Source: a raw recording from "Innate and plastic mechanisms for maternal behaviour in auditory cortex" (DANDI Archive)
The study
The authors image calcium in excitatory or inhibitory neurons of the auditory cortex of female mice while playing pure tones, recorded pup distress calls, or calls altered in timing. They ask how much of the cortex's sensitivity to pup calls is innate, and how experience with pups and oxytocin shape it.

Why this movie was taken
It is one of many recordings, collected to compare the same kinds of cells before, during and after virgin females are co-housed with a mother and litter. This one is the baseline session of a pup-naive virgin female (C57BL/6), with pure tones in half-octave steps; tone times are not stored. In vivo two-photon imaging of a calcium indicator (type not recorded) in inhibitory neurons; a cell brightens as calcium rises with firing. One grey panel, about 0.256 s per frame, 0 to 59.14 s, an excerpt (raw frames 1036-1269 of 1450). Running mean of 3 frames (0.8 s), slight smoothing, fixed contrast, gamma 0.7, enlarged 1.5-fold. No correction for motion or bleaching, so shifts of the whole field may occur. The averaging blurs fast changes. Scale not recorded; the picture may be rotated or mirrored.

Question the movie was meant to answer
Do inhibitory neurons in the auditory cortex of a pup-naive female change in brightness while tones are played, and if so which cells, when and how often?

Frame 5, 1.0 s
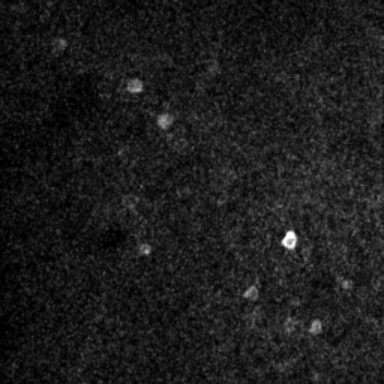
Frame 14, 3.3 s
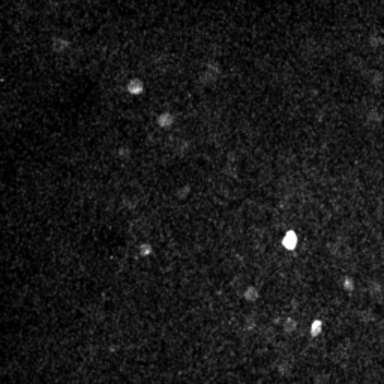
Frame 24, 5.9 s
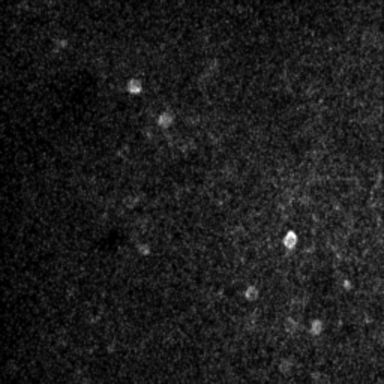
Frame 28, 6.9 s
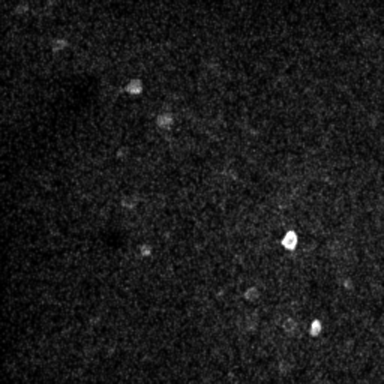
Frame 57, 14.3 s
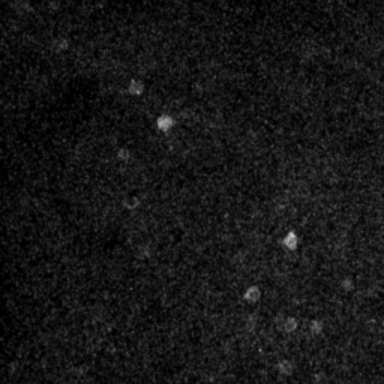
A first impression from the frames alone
Six of the seven main haze rises fall close to a shared 20-frame (about 5.1 s) grid, which could be a hidden tone schedule. Seen: the main haze rises lie near frames 5, 25, 79, 105, 125, 185 and 205 (1.0, 6.1, 20.0, 26.6, 31.7, 47.1 and 52.2 s). All but the one at 20.0 s lie within about a frame of one series spaced by 20 frames. The slots near 11.3, 16.4, 36.9, 42.0 and 57.3 s show no strong haze, and the slot near 21.5 s falls in the decay of the off-grid rise. That off-grid rise is also the one that begins with a clear sideways jolt. Inference: tones may come about every 5.1 s, with only some frequencies driving the interneuron processes strongly, while the 20 s event would be movement- or arousal-driven. If so, the missing stimulus times might be recoverable from the neuropil. Earlier notes called the timing irregular because they followed the somata. Caution: period and phase were chosen after the fact from few events, and depth slips add to some rises.

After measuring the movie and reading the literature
Hidden tone schedule readable from the background haze
In a mouse hearing tones, six of the seven biggest flashes of the faint glow between inhibitory neurons keep to a 5.12-second clock, and the same clock appears in recordings from two of four other mice, so the missing sound times can probably be worked out from the pictures.

The claim needs tests that could not be run: the stimulus logs, the full 1,450 raw frames and a silent control were not available. What follows shows a clock; that the clock is the sound player is inferred.

The recording is limited to inhibitory neurons, and between the cell bodies lies a haze of fine processes. Six of its seven largest rises begin within about 0.6 frame of one phase of a 20-frame (5.12 s) cycle; random events with the period searched do this about once in 4,000 tries. Only the largest rises obey it: 6 of all 18 detected peaks are on the grid, against 1.8 expected, and a fold of all positive steps does not select 20 frames. Six of twelve slots show a clear rise, as expected if only some tones drive this patch of cortex.

The period and phase were then carried to five other recordings that start at other raw frames. Two pass alone: a second mouse hearing tones (p 0.003) and a third hearing calls (p 0.025), where five of five large rises start just after multiples of 40 raw frames. Two are inconclusive and the excitatory one shows nothing. Jointly p is 0.0007, but the three weak ones alone give 0.077. The claim therefore holds for three recordings in three mice, not for the whole dataset. Frame averaging blurs onsets and cannot make this cycle, and cropping at different frames cannot make a shared phase.

The rises are patchy and small over dark vessels, though not zero there, so a minor leak or out-of-focus part remains possible. Unsaturated cell bodies fall or stay level at several of them while the haze gains 16-59%, which argues against a gain step. Motion does not follow the grid. The exception, at 20 s, coincides with a jolt and lights the cell bodies; movement or arousal is plausible but rests on one event.

A further lead: the haze repeats after 180 frames, nine slots, here (r 0.87) and less surely in the other tone recording (0.50, p 0.06; bright cells 0.68, p 0.006), and in none of four call recordings. Nine tones in a fixed order would explain it. Against it, cell bodies here do not repeat (0.10), response maps in the other mouse do not match, and the lag was found after the fact.

Neuropil that follows stimuli more reliably than somata is known in visual cortex (PMC5519560). What is left as new is practical: sound times that the public files lack look recoverable, at least where the haze responds strongly. The interval itself is probably in the Methods, which could not be read.

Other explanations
Chance alignment picked after the fact: about 4%. Against: p about 0.00025 with period search and the same phase in two other mice. For: 20 is not the best period in a full fold of this movie, and 3 of 5 other movies are not significant alone.
Light leak, gain step or electrical artefact locked to the sound: about 4%. For: vessel pixels rise too (8.4 of 40.6 units at frame 24), so a small additive part or out-of-focus spill is not excluded. Against: uneven map, silent slots, and unsaturated somata that fall or stay level, against a gain step. The brightest cell is partly saturated (up to 17% of pixels) and proves little at four of the five events.
Movement or focus slips: about 2% for on-grid rises. Motion peaks (17-20, 76-77, 92-96, 129, 151, 179-180) do not follow the grid. Favoured, untested, for the 20 s rise.
Acquisition cycle unrelated to sound: about 1%. Against: 40 frames in NV41.
Spontaneous slow rhythm: about 1%. It should not restart at raw multiples in different mice.
Processing: the 3-frame mean blurs onsets by about a frame and the 7-frame mean by more, but neither can make a 20-frame cycle; the excerpts start at different raw frames (1036, 206, 228), so cropping cannot make the shared phase. Display clipping is rare (0.02% saturated, 0.9% zero). The excerpt does limit the count to 12 slots.

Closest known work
Nearest: PMC5519560 (passages opened), mouse V1: neuropil responses to visual stimuli are stronger and more reliable than somatic ones and depend on brain state. Same: neuropil reports the stimulus better than nearby somata. Different: vision, mixed labelling, known stimulus times. Left as new: recovering unlogged sound times from haze in a recording limited to inhibitory cells.
PMC7269667 (passages opened), ferret and mouse tone tuning: neuropil changes apparent tuning and adds apparent tonotopic order. Different: treated as contamination.
PMC5614559 (passages opened): thalamic axons in mouse auditory cortex respond to tones. Different: source of processes; random order at about 0.66 Hz.
PMC8387235 (passages opened): later paper that cites the source; mapping tones at 0.5-1 Hz, unlike the 0.2 Hz here.
PMC6751373 (abstract only): movement modulates auditory cortex; fits the off-grid event.

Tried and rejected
Full folding of this movie does not pick 20 frames (best 25.5, 16.25 or 18). Per-soma steps at slots were mostly within their own noise, with no consistent locking. NV106 calls: 3 of 4 events near the phase but p 0.18. EV104 calls: 1 of 7 events near the phase, 1.4 expected. NV37: 2 of 13, 2.6 expected. Lag-9 map matching in NV106 tones was negative. The earlier argument that the brightest soma's fall excludes a gain step was replaced by unsaturated somata, because that cell is partly saturated and may simply be decaying.

